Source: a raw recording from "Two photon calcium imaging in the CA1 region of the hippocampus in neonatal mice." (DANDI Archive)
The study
The authors image hippocampal area CA1 with a two-photon microscope in unanaesthetised, head-fixed mouse pups aged 5 to 12 days, usually recording the pups' spontaneous movements at the same time. They ask how the activity of pyramidal cells and inhibitory interneurons relates to the pup's own movements, and whether that changes with age.

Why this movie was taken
It is one of many recordings of spontaneous activity across ages; nobody chose it for what it shows, and it may be uneventful. Wild-type (SWISS) pup, postnatal day 7, CA1 pyramidal cell layer. GCaMP6s (grey, brighter when calcium rises) was delivered by AAV under the Syn promoter, injected into the ventricle at P0, and is expressed in pyramidal cells and interneurons; no marker separates them. One panel, 1 µm per pixel (nominal). 170 frames, about 0.35 s apart, 0 to 59.48 s; each averages 3 raw frames. No stimulus. Recorded movements: twitches at 7.9-8.9, 19.7, 39.7 and 51.9 s; unclassified movements at 55.8-59.5 s. Motion-corrected by the authors, edges trimmed, lightly smoothed, fixed contrast, bleaching not corrected. Body movements can shift the focal plane; the picture may be rotated or mirrored.

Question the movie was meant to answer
Does fluorescence in the CA1 pyramidal layer change over this minute, where and when, and do any changes bear a relation in time to the pup's movements?

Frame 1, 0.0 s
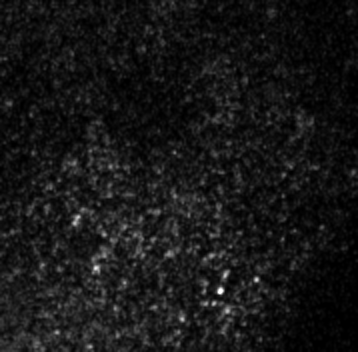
The CA1 pyramidal layer of this seven-day-old pup is a sheet of tightly packed excitatory pyramidal cells, with scattered inhibitory interneurons among and around them. When either type fires, calcium enters through voltage-gated channels. GCaMP6s binds it and brightens, then fades over about a second or more, so brief spike bursts appear as slower flashes. In other work on pups of this age, limb twitches send sensory feedback through the thalamus and entorhinal cortex to CA1, often followed by synchronous activity in many cells, while local inhibition onto cell bodies is still maturing. The recording asks whether such activity appears here around the pup's spontaneous twitches, the first of which comes almost eight seconds from now.

At this moment most of the layer is probably near resting calcium: the tissue is dim and grainy, and few cell bodies stand out. A small group of compact bright spots, the strongest with a short elongated neighbour, may be active cells or processes, but could equally be neurons with high expression or steadily raised calcium; one frame cannot tell these apart. The nearly dark side of the field probably holds little labelled tissue in focus, so its silence says little about firing.

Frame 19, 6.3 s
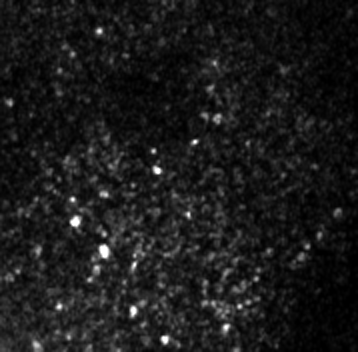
A loosely synchronous burst of activity has now recruited many neurons across the layer, about 1.6 s before the first recorded twitch, so that twitch cannot have triggered it. For the first five seconds firing was sparse: the strongest spot of the opening frame dimmed within about two seconds, which fits a decaying calcium transient, while one cell flashed near 2 s and again near 4 s. By 5.3 s a few scattered cells had brightened, and a second later roughly twenty had, separated by neighbours that stayed dim.

Steady landmarks, including a row of small spots and one persistently bright cell, keep their places, so a focal shift is unlikely to explain the whole change. Shared excitatory input, perhaps from CA3 or entorhinal cortex, probably brought these cells to threshold together. That drive may be internally generated, or feedback from a small movement that was not scored; these frames cannot separate the two.

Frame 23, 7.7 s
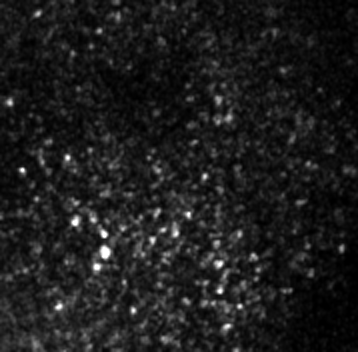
Firing is passing from one set of neurons to another while the burst still grows, so it is not a single volley but recruitment staggered over more than a second. Many cells that were bright at 6.3 s, such as the one near the centre of the layer, have faded over about a second, as expected when spiking stops and GCaMP6s slowly releases calcium. Others switch on faster than these fade, a few on the flank by 7.0 s, then a looser group in the densely labelled part of the layer by 7.7 s, so the brightly active cells increase from about twenty to about thirty. The newcomers are scattered among dim neighbours, with no clear travelling front.

The brightest cell and the row of small spots hold their places, so a change of focus is unlikely to explain this turnover. Sustained excitatory drive probably reaches different cells at different times, with some local excitation or inhibition shaping the order. Most of this precedes the twitch at 7.9 s, though the latest onsets fall too close to it to order reliably.

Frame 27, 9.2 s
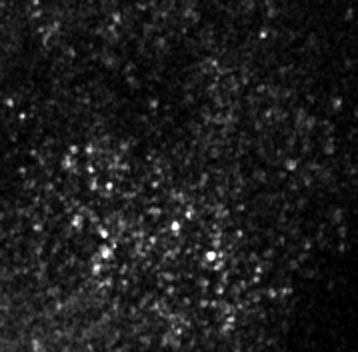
CA1's burst reaches its height during the twitch (7.9-8.9 s), then recruitment almost stops. New neurons keep joining through 8.8 s at about the rate seen before the pup moved, so the movement brings no abrupt surge, and by 9.2 s hardly any are added. Neurons active at 7.7 s, including a trio away from the dense region and several scattered cells, fade as their calcium clears. Meanwhile a neuron lights up by 8.4 s beside an already active cell and stays bright while that neighbour dims, so adjacent cells fire on separate schedules. Another cell near the middle of the dense region also climbs by 8.4 s and stays high, suggesting continued spiking.

A loose cluster of about five cells brightens between 8.4 and 9.2 s. Sensory feedback from the twitch could contribute, but the ongoing burst could equally have recruited them; one twitch cannot decide. The 8.1 s image is slightly streaked, probably by movement, yet landmark cells keep their places and the new signals outlast it. The cell that was brightest at 6.3 s now fades; it was dim until about 6 s, so its brightness was a large calcium transient rather than steady high expression.

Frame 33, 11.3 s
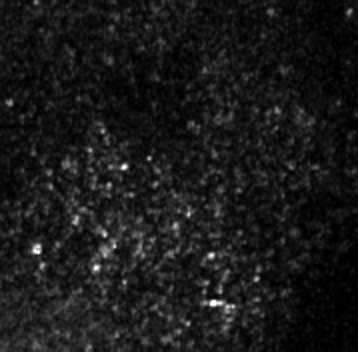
The burst is winding down: most neurons active at 9.2 s have stopped spiking or nearly so, and their calcium is clearing. The brightest cell fades gradually over about two seconds. So do its active neighbour across the dense region and a chain of cells on the flank, while their positions hold, so this looks like indicator decay, perhaps prolonged by a few trailing spikes, rather than loss of focus.

A few neurons still join late. Some half a dozen, mostly in the sparsely labelled part of the layer, brighten together at 9.9 s, and another flashes by 10.2 s and is fading by 11.3 s. A spot within a short row brightens sharply at 10.6 s, along with neighbouring spots in line with it, and stays high. At 10.9 s a pair of nearby cells lights up on the outer flank. The row may be a soma with beaded processes, possibly an interneuron, but shape alone cannot settle that.

These onsets come 1-2 s after the twitch ended, which makes direct sensory feedback a less likely cause than residual network excitation or independent firing.

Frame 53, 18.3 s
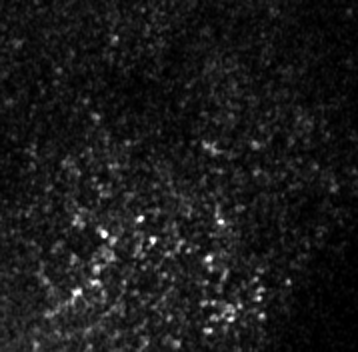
CA1 idles at a low level, falls nearly silent, then a second synchronous burst recruits roughly twenty bright neurons, with more weakly active ones, within about a second, between 17.2 and 18.3 s. After the first burst cleared, some twenty scattered cells brightened in ones and twos between 12.3 and 14.4 s, on the flanks and in the dense region, while the bright spot in the row faded over about three seconds. Only from about 15.5 to 17.2 s is the layer close to quiet, with one neuron lighting up by 15.8 s and decaying by 18.3 s. Another stays raised from 12.3 to 17.2 s, suggesting repeated spiking.

The burst is concentrated in the densely labelled region, including a tight group around the row, and one active cell appears to continue into a thin process, probably a neurite filled with calcium. The row and an elongated structure nearby hold their places, which argues against a change of focus. A cell active at 11.3 s, or its close neighbour, lights up again.

Again the onset precedes a scored twitch, here by about 2 s, so that twitch cannot be the trigger. Internal drive or an unscored movement remain possible; two cases may be coincidence.

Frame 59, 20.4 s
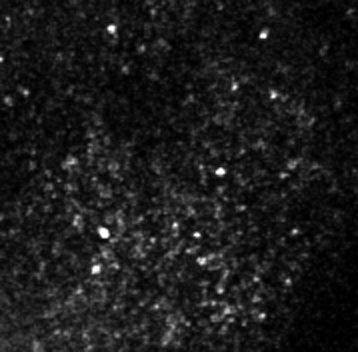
The second burst, like the first, passes from one set of neurons to another across the twitch (19.7 s). Several cells bright at 18.3 s, and the neurite-like process, fade by about 19.4 s, while the tight group around the row clears more slowly. The strongest cell stays high throughout, suggesting repeated spiking. A neighbour below it in the dense region switches on by 19.0 s, peaks around 19.4-19.7 s and then dims. At 19.4 s new cells appear further out, including two in the sparsely labelled part of the layer, so these too precede the twitch.

By 20.4 s, about 0.7 s after the twitch, a handful more light up, mostly in that sparse region. This delay suits sensory feedback, and resembles the small group after the first twitch, but continuing burst recruitment would look the same. The 20.1 s frame is streaked, probably by movement, yet bright cells keep their places, which argues against a lasting focal shift. There is still no layer-wide surge.

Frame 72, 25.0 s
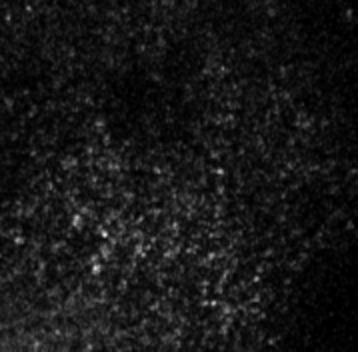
The second burst runs out: CA1 recruits a last set of about twenty neurons, then stops adding new ones and falls nearly silent. The late joiners appear at 20.8-21.8 s, about half of them at once at 20.8 s, most of them weak. They include a cell beside the strongest one that peaks near 21.8 s, a small group on the flank, and a cell at the edge of the dense region. They trail the twitch by about 1.1-2 s, as some did in the first burst, so direct sensory feedback is again less likely than residual network excitation.

Two cells in the sparse region fade within about two seconds, as if spiking had simply stopped. The strongest cell declines over more than four seconds, and a neuron near the centre brightens again at 22.5 s before fading, so some spiking probably continued in both.

The row of spots and the elongated structure stay visible, which argues against lost focus. Fading excitatory drive, inhibition or cellular fatigue could each end the burst; calcium signals alone cannot tell which.

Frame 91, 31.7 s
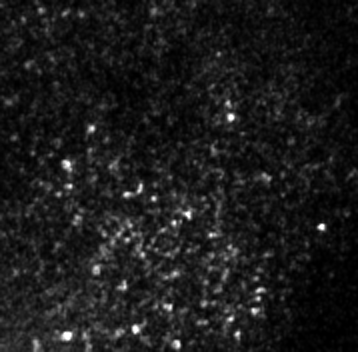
CA1 fires a third synchronous burst, and this one has no recorded movement near it: the last twitch was about 12 s earlier and the next is 8 s away. Between 30.6 and 31.7 s some thirty scattered neurons become bright, with others rising more weakly, from the dense region to both flanks and the sparse part of the layer.

Until 28 s, cells fire largely one at a time. One beside the elongated structure flashes at 26.0 s, and a cell with a short, process-like extension follows at 27.1 s and fades by 29.6 s. Then a small group of about a dozen, including two on the flank and a cell that was very active in the first burst, brightens almost together at 28.2-28.5 s and dies away by 29.9 s without spreading. A neuron in the nearly dark region lights by 30.6 s and stays bright into the burst, so that region does contain some active cells.

The row and elongated structure hold their places, arguing against a focal shift. This burst weakens the suggested pre-twitch link and favours internal drive, though an unscored movement remains possible. The small group that failed to grow suggests that CA1 needs enough co-active cells, or enough shared input, to enter a burst. Burst onsets lie roughly 12-13 s apart, but three cannot establish a rhythm.

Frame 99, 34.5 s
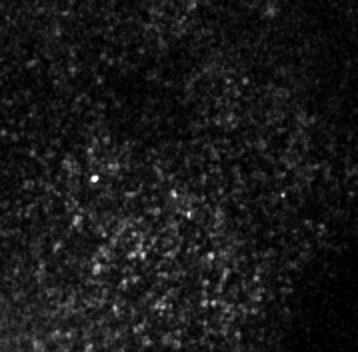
The third burst peaks and then collapses quickly, with no recorded twitch. Activity still climbs slightly to 32.0-32.4 s as some fifteen more cells join, among them a cell and a nearby pair in the dense region and another beside the active cell in the nearly dark region. Recruitment then stops almost completely. Most neurons bright at 31.7 s, including the scattered flank cells and a curved, process-like structure, fade by about 33.1-33.4 s, as expected when spiking stops and calcium clears. The newcomer in the dense region and a cell near the centre fade more slowly, probably through a few trailing spikes.

CA1 then returns to sparse firing. One flank neuron starts to rise at 33.4 s, as the burst is ending, is very bright by 33.8 s and stays high, while its neighbours remain quiet. Several steady cells hold their places, so focus is not the cause.

The two bursts that overlapped twitches kept adding cells for three to four seconds; this one stopped within about two. Twitch feedback may therefore prolong bursts it did not start, but three bursts cannot establish that, and this one may simply have had weaker drive.

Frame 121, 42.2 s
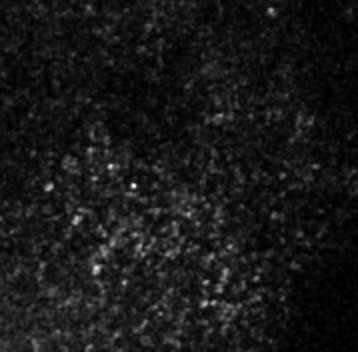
CA1 enters a fourth period of collective activity almost at once, about five seconds before the third twitch (39.7 s), and it ends just after that twitch. Unlike the earlier bursts it is prolonged and staggered: some thirty neurons join at 34.8-35.5 s, activity dips near 36.5 s, then another fifty or more take turns between 37.0 and 39.4 s. At either peak about as many cells are active together as in the second burst, spread from the dense region to the flanks. Early recruits include a strong cell at the edge of the dense region and a close pair in the dim zone, both lit by 35.9 s; an intense, elongated signal is lit by 38.0 s and lasts to about 39.8 s. The flank neuron lit earlier stays high to about 37 s and fades slowly, suggesting continued spiking.

Activity is already near its peak at 39.1-39.4 s, so the twitch cannot have started it. Afterward recruitment drops to two to four cells per frame, including newcomers on one flank at 40.8 s, and few cells remain bright at 42.2 s.

The row and elongated structure stay in place. A twitch therefore does not reliably evoke or sustain a burst here, weakening the idea that feedback prolongs activity, although network state could gate its effect. Recurrent excitation or repeated waves of afferent input probably kept this period going.

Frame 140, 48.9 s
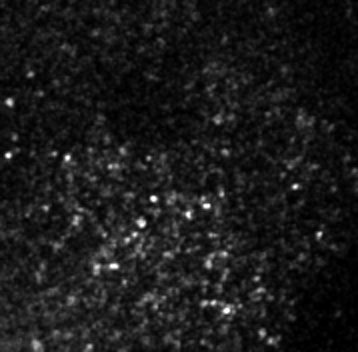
CA1 builds activity gradually here, in two overlapping steps, and reaches a burst-like level by 48.9 s, 3 s before the next recorded twitch and 9 s after the last. After a near-silent moment at 42.6 s and one strong flash at 43.3 s, about a dozen bright cells are active at 44.3 s, including an intense flank cell that peaks near 45 s and fades by about 47 s. Another mix is active at 45.8 s. Recruitment eases around 46.1-46.5 s, then resumes from 47.5 s. By 48.9 s some twenty neurons are bright, many newly so, from the dense region to both flanks.

One cell brightens together with a short tapering process at 45.8 s, stays high to about 47 s and fades by 48.9 s, suggesting calcium in a soma and its proximal neurite. The row of spots flares from 47.2 s with a neighbour that outlasts it, so the row is not merely an inert landmark.

The elongated structure stays in place, arguing against refocusing. Slowly accumulating recurrent or afferent excitation probably drives this build-up. With the prolonged activity of 35-40 s also intervening, burst timing fits no fixed 12-14 s rhythm.

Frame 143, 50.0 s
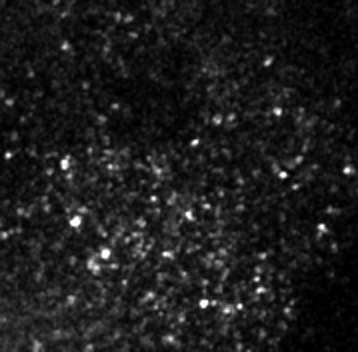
The gradual build-up has become a full burst, with CA1 recruiting new neurons faster than the first ones fall silent. By 50.0 s some thirty-five cells are bright, all about 2 s before the next recorded twitch, so that twitch cannot have started this. A neuron in the dense region climbs from faint to very bright by 49.3-49.6 s and stays high, and another lights up by 49.6 s just as its immediate neighbour fades. Several cells in the sparse region switch on between 49.3 and 50.0 s, over the same interval as recruits in the dense region, so there is no clean travelling front.

Central cells bright at 48.9 s are meanwhile dimming, probably because their spiking has stopped or slowed. One end of the row flares at 50.0 s while its adjacent spot barely changes, which weakens my earlier suggestion of one soma with beaded processes; separate cells now seem likelier. Spreading excitation or staggered afferent drive could produce this sequence.

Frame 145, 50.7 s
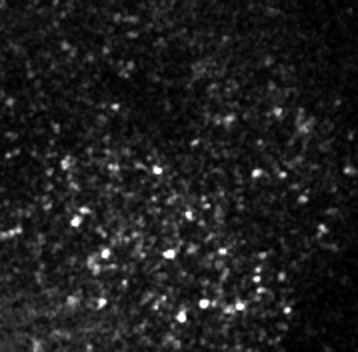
The burst is still recruiting, with fresh neurons replacing those going quiet 1.2-1.9 s before the next recorded twitch. Two cells in the dense region go from faint to near their brightest within one frame, by 50.3 s, suggesting abrupt, closely spaced spikes. Others, including one in the sparse region and the neighbour of a persistently active cell, climb over two frames, as continued firing would produce. By 50.7 s another cell lights up at the edge of the dense region, and a line of spots on the flank brightens along its length, either a calcium-filled neurite or neighbouring cells.

Several outlying cells bright at 50.0 s fade at once, while four strong ones in the dense region stay high and in place, so focus has not shifted. The opposite end of the row now climbs while the spots between change little, further favouring separate cells. The continued turnover suggests excitatory drive is still arriving or recirculating before the twitch.

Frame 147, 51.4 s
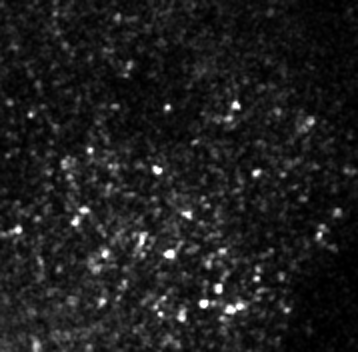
The burst is still exchanging members half a second before the twitch scored at 51.9 s, so the excitatory drive behind it has not run out, and these recruits cannot be responses to that twitch. Onsets span the layer: in the dense region one neuron goes from background to among the brightest across two frames, and a cell beside an already active one climbs over the same time, as several spikes in succession would produce. In the sparse region two cells appear by 51.0 s and are stronger at 51.4 s, while other newcomers light up on both flanks.

A short elongated signal also switches on at 51.0 s and persists, probably a calcium-filled dendrite or a slender cell. The flank line has dimmed except at its end, which stays bright; that suggests a soma outlasting its process, or a separate cell.

Several outlying cells fade together, yet four strong neurons hold steady, so cells are probably falling silent rather than leaving focus.

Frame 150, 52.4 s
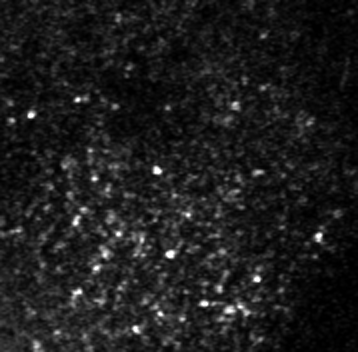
The burst briefly loses members as the twitch (51.9 s) occurs, then begins to recruit again about half a second later, with no sudden layer-wide surge. Four clear recruits are already bright by 51.7 s: one beside the elongated structure, one at the margin of the dense region, and two in the sparse region, one of them already faintly active. They nominally precede the twitch, though each frame averages about a third of a second, so the order is tight.

At 52.1 s activity dips and only a few cells join, the clearest at the flank of the dense region. By 52.4 s about fifteen neurons are rising together, in the dense region, both flanks and the sparse part of the layer, among them the flank neuron that lit up at the end of the third burst. That delay suits sensory feedback, allowing for the indicator's rise; in anaesthetised rat pups a limb stimulus evokes an early sharp wave after about 0.2 s, in roughly a third of trials [PMC10217913]. Continuing turnover could explain it too.

Many earlier participants dim, including one of the four strong cells by 52.1 s, probably as spiking stops. Streaking at 52.4 s may exaggerate the loss, yet two strong neurons stay bright in place, so a large focal shift is unlikely.

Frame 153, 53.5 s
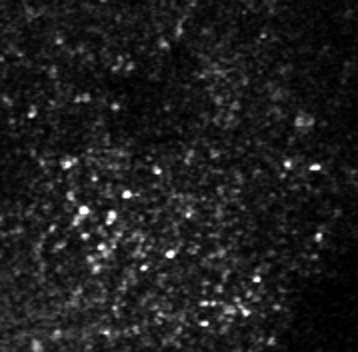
CA1 recruits a fresh set of neurons after the twitch (51.9 s), enough to hold the burst near its maximum. Some fifty cells join between 52.4 and 53.5 s, after only a handful at 52.1 s. By 52.8 s, about 0.9 s after the twitch, one neuron in the dense region has jumped from faint to very bright beside a fading neighbour, and a touching pair nearby has risen with it. All stay high, as continued spiking would produce. By 53.1 s another dense-region cell and two on the flank join. By 53.5 s there is one more in the dense region, while a loose group and a thin process-like signal emerge in the sparse region.

The strongest persistent neuron and the row hold their places, so refocusing is unlikely to explain the main recruits; the faint sparse-region signals, seen while frames are still slightly streaked, are less certain.

This is the clearest candidate yet for sensory feedback, and larger than the groups after the first two twitches. However, the burst was already under way and recruited just as fast at 49-50 s, before any twitch, while the third twitch brought few newcomers. Recruits more than a second after the twitch are also late for direct feedback, so renewed internal drive remains plausible.

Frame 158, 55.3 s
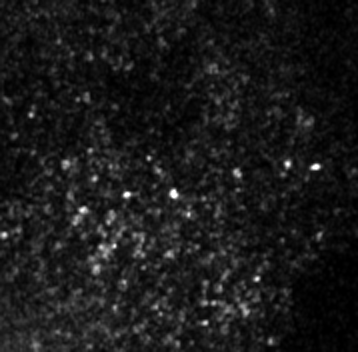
The burst is running down: CA1 loses active neurons much faster than it adds them. In the dense region, the touching pair recruited after the twitch, a strong cell and its smaller neighbour fade over about a second to a second and a half, as expected once spiking stops and calcium clears. The brightest post-twitch cell declines more slowly, probably with some trailing spikes. The thin process and loose group in the sparse region persist for several frames while dimming, so they now look more like real transients than at 53.5 s.

Recruitment has dwindled to single cells: one beyond the dense region with a small, weaker one by 53.8 s, a flank cell by 54.6 s, and one that jumps from faint to very bright by 54.9 s. Coming about 2-3 s after the twitch, these favour residual excitation or independent firing over direct feedback; they also precede the movement scored from 55.8 s. The persistently bright cell and the row stay in place, so lost focus is unlikely.

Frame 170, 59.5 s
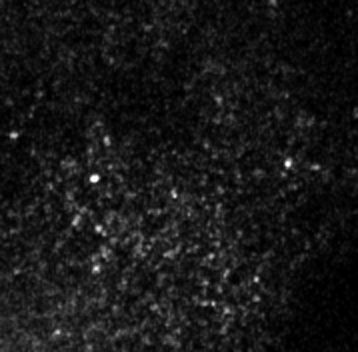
CA1 settles into sparse firing during the pup's unclassified movement (55.8-59.5 s), with no burst even though this movement lasts much longer than any twitch. Most of the previous burst clears by 56.7 s. A flank neuron rises by 55.6 s, just before the scored movement, and fades from about 57 s. A strong central cell dims by 56.3 s, rebounds by 57.4 s, peaks near 57.7 s and fades again, as a second round of spiking would produce. About ten cells, mostly weak and including several in the sparse region, join at 56.3-57.0 s, roughly 0.5-1.2 s into the movement. Later recruits are scattered in time: one by 58.1 s, then two by 58.8 s, one of which, the flank neuron last lit after the fourth twitch, is still bright at the end.

The row and other landmarks keep their places, so lost focus is unlikely to explain the quiet, though movement could hide weak signals. Sensory feedback may drive the small early group and some individual cells, but the circuit may be less excitable after the long burst. Across this minute, movement neither reliably triggers bursts nor is required for them; any response later than 59.5 s is unrecorded.

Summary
Pyramidal cells and interneurons in this seven-day-old CA1 fire sparsely at rest (0.0 s), punctuated by collective activity in which calcium entry brightens GCaMP6s in about twenty to forty-five scattered neurons at once. There are five such periods. The first starts near 6 s and peaks at about 8.4 s; the second starts near 17.8 s and adds cells until 21.8 s; the third runs from about 31 to 33.4 s; the fourth is a staggered period from 34.8 to about 40 s; the last builds from about 43 s, is strongest at 50-53.5 s and clears by 56.7 s. Each recruits different cells in turn, many more in total than are bright together, with dim neighbours between active ones and no clear travelling front. Cells typically fade to half in about a second, reflecting calcium clearance; slower fading in some probably means continued spiking. Between these periods smaller groups fire, as at 13-14 and 28.5 s. Shared excitatory input plus recurrent excitation probably drives the collective activity, but calcium signals alone cannot identify the source.

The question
Fluorescence clearly changes, in discrete cells across the layer and most densely in the strongly labelled region; compare 0.0 s with 18.3 and 51.4 s. The relation to movement is only partly answered. All four twitches fell during raised activity, but every one of those periods had begun about 2 s or more earlier (near 6, 17.8, 34.8 and 43 s), so the twitches did not trigger them. The burst at 31.7 s had no scored movement nearby. Recruitment did not rise consistently after twitches: it nearly stopped as the first ended (9.2 s), fell after the third (39.7 s), and picked up after the second (20.4-20.8 s) and most clearly the fourth (52.4-53.5 s). Those two rises allow sensory feedback, but ongoing bursts explain them too. The movement from 55.8 s met only a small group and scattered cells. Sliding the four twitch times around the minute rarely (about 1% of shifts) meets activity as high, which suggests a shared state; but activity is raised for nearly half the minute and changes slowly, so four twitches in one pup cannot exclude chance.

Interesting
1. Twitches occur during raised CA1 activity that starts seconds earlier. A shared arousal or sleep state, or an unscored movement, could favour both. A brainstem motor copy alone fits less well: in infant rats such signals peak sharply around twitch onset [PMC6281370]. Low confidence: coincidence is possible. Test with nuchal and limb EMG over long recordings, comparing onset lags with time-shuffled twitches.

2. One flank neuron rises as the third burst collapses (33.4-33.8 s) and stays bright for about five seconds, far longer than most cells. It lights again at 52.4 s, half a second after a twitch, and at 58.8 s during the last movement. It does take part in the last burst, so it is not excluded from collective activity. Its long signals may mean repeated spiking, perhaps in an interneuron; the movement timing may be chance. Test by tracing it in longer recordings, with an interneuron marker.

3. The longest movement, just after the largest burst, met sparse firing. CA1 may be temporarily refractory through synaptic depression, adaptation or inhibition; a network model of developing CA1 predicts refractoriness that lengthens with burst size [PMC9762703]. However, the fourth period began within about a second or two of the smaller third burst's collapse, so any refractoriness is not absolute. Low confidence, from one case. Test by delivering tactile stimuli at set delays after bursts of different sizes, then repeating with GABA-A receptors or adaptation currents blocked.

